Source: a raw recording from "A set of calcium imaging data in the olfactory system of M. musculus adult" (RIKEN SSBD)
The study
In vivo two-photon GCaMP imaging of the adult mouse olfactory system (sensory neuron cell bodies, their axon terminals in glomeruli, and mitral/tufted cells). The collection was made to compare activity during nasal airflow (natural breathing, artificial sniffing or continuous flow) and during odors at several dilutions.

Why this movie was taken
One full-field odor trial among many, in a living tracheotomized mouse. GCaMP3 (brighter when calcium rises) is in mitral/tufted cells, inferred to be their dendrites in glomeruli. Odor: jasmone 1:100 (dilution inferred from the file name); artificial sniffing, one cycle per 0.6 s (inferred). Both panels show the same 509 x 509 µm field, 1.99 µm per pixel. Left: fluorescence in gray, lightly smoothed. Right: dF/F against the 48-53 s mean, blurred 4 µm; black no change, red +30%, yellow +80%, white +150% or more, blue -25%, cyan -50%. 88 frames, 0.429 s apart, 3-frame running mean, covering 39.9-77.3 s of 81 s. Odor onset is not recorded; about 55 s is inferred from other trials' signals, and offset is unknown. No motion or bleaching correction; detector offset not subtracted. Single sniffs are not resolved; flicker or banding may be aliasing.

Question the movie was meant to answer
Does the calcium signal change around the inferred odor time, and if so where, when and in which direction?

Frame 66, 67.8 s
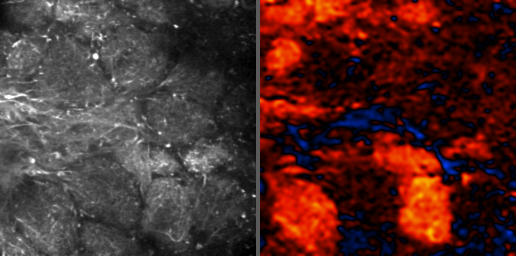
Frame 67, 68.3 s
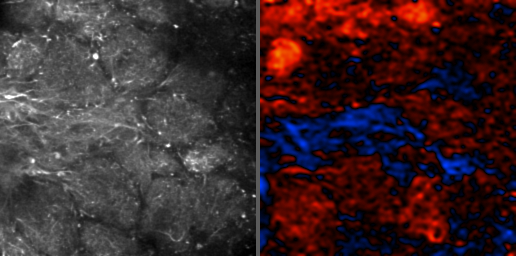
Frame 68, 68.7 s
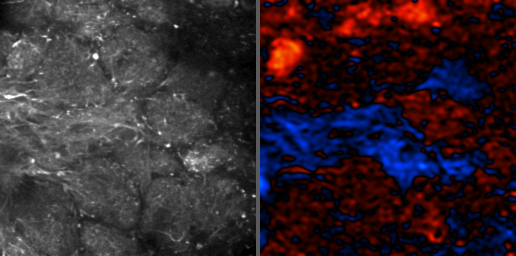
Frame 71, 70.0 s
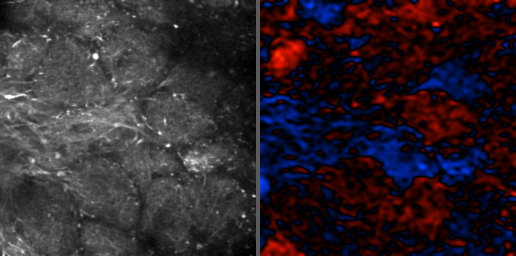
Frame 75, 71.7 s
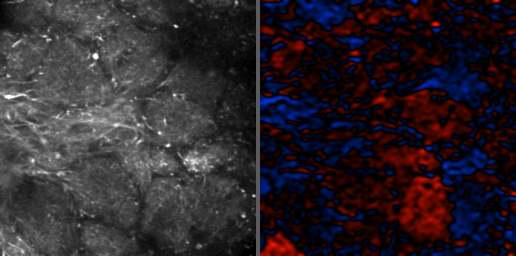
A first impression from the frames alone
Two abutting territories that rise together in odor split afterwards, then share a second rise in sequence. Seen: both rise strongly together and are nearly one continuous bright zone during odor. At offset the joining territory falls to about -15% (69.1 s) while the strongest responder stays positive. The strongest responder then climbs from 70.9 s and peaks near 17% at 73.4 s; the joining territory follows and reaches about 20% at 74.7 s, until both fade by 77.3 s. Neighbours do not share it. Inference: they may be different glomeruli, or a tuft and its dendrites with different inhibition or after-hyperpolarization. The second rise could be rebound, re-entry of residual odor, recovered airflow drive, or local focus change. The staggered peaks suggest an undershoot superimposed on a common slow excitation.

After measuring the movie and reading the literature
Neighboring smell units part ways after the odor
Two touching patches of the mouse smell center light up together during an odor, but when it ends one dips below its resting level while the other does not, and over the next few seconds both rise again to a level that no other strongly odor-activated patch in view reaches, in all three recorded trials of this one field.

Jasmone drives two touching patches of mitral/tufted dendrites in the lower right of this field. During odor they look like one bright zone (about +130% and +88%). The question was whether they then separate and share a staggered second rise. What causes either event could not be tested here: there is no blank, other odor, sensory-axon recording, airflow trace or z-stack, and all three trials are one field.

The separation is seen in 3 of 3 trials. Just after the fall the joining patch is at -20, -25 and -23%, the strong patch at +5 to +8%. The border is sharp. Both then rise, to +16-21% and +11-19%, against pre-odor noise of about 2%. Sub-pixel steps at 62, 66 and 72 s in different trials cannot explain a climb near 70 s in each.

The pattern is selective. Only 12 of 378 tiles undershoot and then exceed baseline in every trial, all in or at the edge of the joining patch. Among strongly activated tiles, the late rise is in 32 of 32 in the pair and 2 of 36 elsewhere, both touching its edges. It is not exclusive: a patch suppressed by odor also ends about 10% up.

The staggered peaks do not hold. In trial 9 their order reverses, and the 3-frame mean and aliased ripple are enough to shift peaks. Fits start both climbs at nearly the same time, except one; the joining patch begins deeper and is slower. That agrees with the first reader's closing idea of an undershoot on a common slow excitation.

The patches differ before odor: the joining patch fluctuates with the mesh (r about 0.8), the strong patch does not (r about 0). Across the field, this coupling predicts the undershoot in held-out trials (rho about -0.45 outside the mesh; 54 of 100 coupled tiles against 11 of 278). But 46 coupled tiles do not undershoot reliably, an uncoupled patch does, and the link is weak among the strongest responders outside the pair. I infer separate glomeruli and a suppression of ongoing, perhaps airflow-driven, activity.

The late rise remains open. Its size goes with odor amplitude (r 0.57), which favors residual odor, but that relation comes from the pair and turns negative without it. Slow network excitation also remains.

Post-odor suppression of active glomeruli, rebound and lasting after-activity are published (PMC13066794). What is left is one reproducible pair of neighbors with different aftermaths, and the partial link to resting fluctuations. The likely source paper could not be read. I judge it a new instance of a known kind.

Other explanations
1. Focus or motion change: under 5%. The only detected movement is one y-step of 0.4-0.8 px, at 62.2, 66.1 and 71.7 s in trials 8, 7 and 9, while the climb starts near 70 s in all. No duplicate frames. Slow axial drift was not measured directly.

2. Residual odor as the source of the LATE RISE: about 35%, compatible with the main explanation. For: the pair are top responders of the lower field, and odor amplitude correlates 0.57 with the late plateau over activated tiles. Against: without the pair the relation turns negative (rho -0.26 to -0.32), and 34 of 36 other strongly activated tiles do not stay above +5%. One high-affinity receptor type cannot be excluded.

3. Intrinsic or network rebound after inhibition: about 30% for the late rise. Fits the odor-suppressed patch; fits the strong patch poorly, which shows no undershoot.

4. Recovered airflow drive: about 15% for the late rise. Fits the joining patch's return to baseline, not values above it, and not the strong patch.

5. One glomerulus, tuft and dendrites behaving differently: about 15%. Against: different pre-odor fluctuations and a sharp border. Needs a z-stack.

6. Bleaching or baseline drift: under 3%. Lower-left patch drifts about -1 to -6%.

7. Processing: the 3-frame mean (1.29 s) and aliased sniffing can shift a peak by 1-3 frames, so they could produce the 'sequence'; they cannot produce a spatially bounded undershoot of about 2 s or a plateau of about 5 s repeated in 3 trials. Unsubtracted detector offset and display clipping can scale dF/F but not reverse its sign. The clip's end at 77.3 s hides how the rise ends.

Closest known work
NEAREST: PMC13066794 (opened): mitral/tufted glomerular GCaMP6f imaging in mice. Same: glomeruli active in odor are suppressed after offset, suppressed ones rebound, odor-specific patterns last 10 s or more. Differs: a population anticorrelation. Left as new: in the passages read, no glomerulus undershoots and then exceeds baseline beside a co-activated one that does not undershoot, and no link of undershoot to pre-odor fluctuations.

PMC3578271 (opened): juxtaglomerular OFF cells and rebound firing after odor inhibition; single cells, not glomerular dendrites.

PMC4219419 (opened): mitral cells occasionally give off responses; none in almost 1000 tufted cell-odor pairs.

PMC8059884 (opened): glutamate input differs by glomerulus, including slow returns after offset; no undershoot followed by a second rise in the passages read.

PMC13116878 (opened): basal glomerular activity is partly airflow-driven and differs by glomerulus; does not treat odor offset in the passages read.

PMC4585128 (opened): habituation to a 30 s odor; no match for offset or undershoot terms.

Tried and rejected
- Motion: y-steps fall at different times from the climb.
- Mixture of mesh spill-over and strong patch: joining patch is deeper than either.
- Sequential peaks: order reverses in trial 9; lag-correlation is best at 3 frames in trials 7 and 8 but flat in trial 9.
- Airflow start/stop maps: first-frame map is mesh-like but inconsistent by trial; the last-frame drop is consistent; neither proves airflow switching.
- Undershoot set by odor amplitude: r = 0.12, rho 0.04-0.10 in activated tiles outside the mesh.
- My own earlier claim that aftermaths are 'not predicted by response size' was too wide: it holds for the undershoot, but the late plateau correlates 0.57 with odor amplitude because of the pair. Withdrawn for the plateau.
- Coupling as predictor of the late rise: found nothing.
- Control window of tiles before odor: SD 1.6-2.0%, largest tile 6-11%.

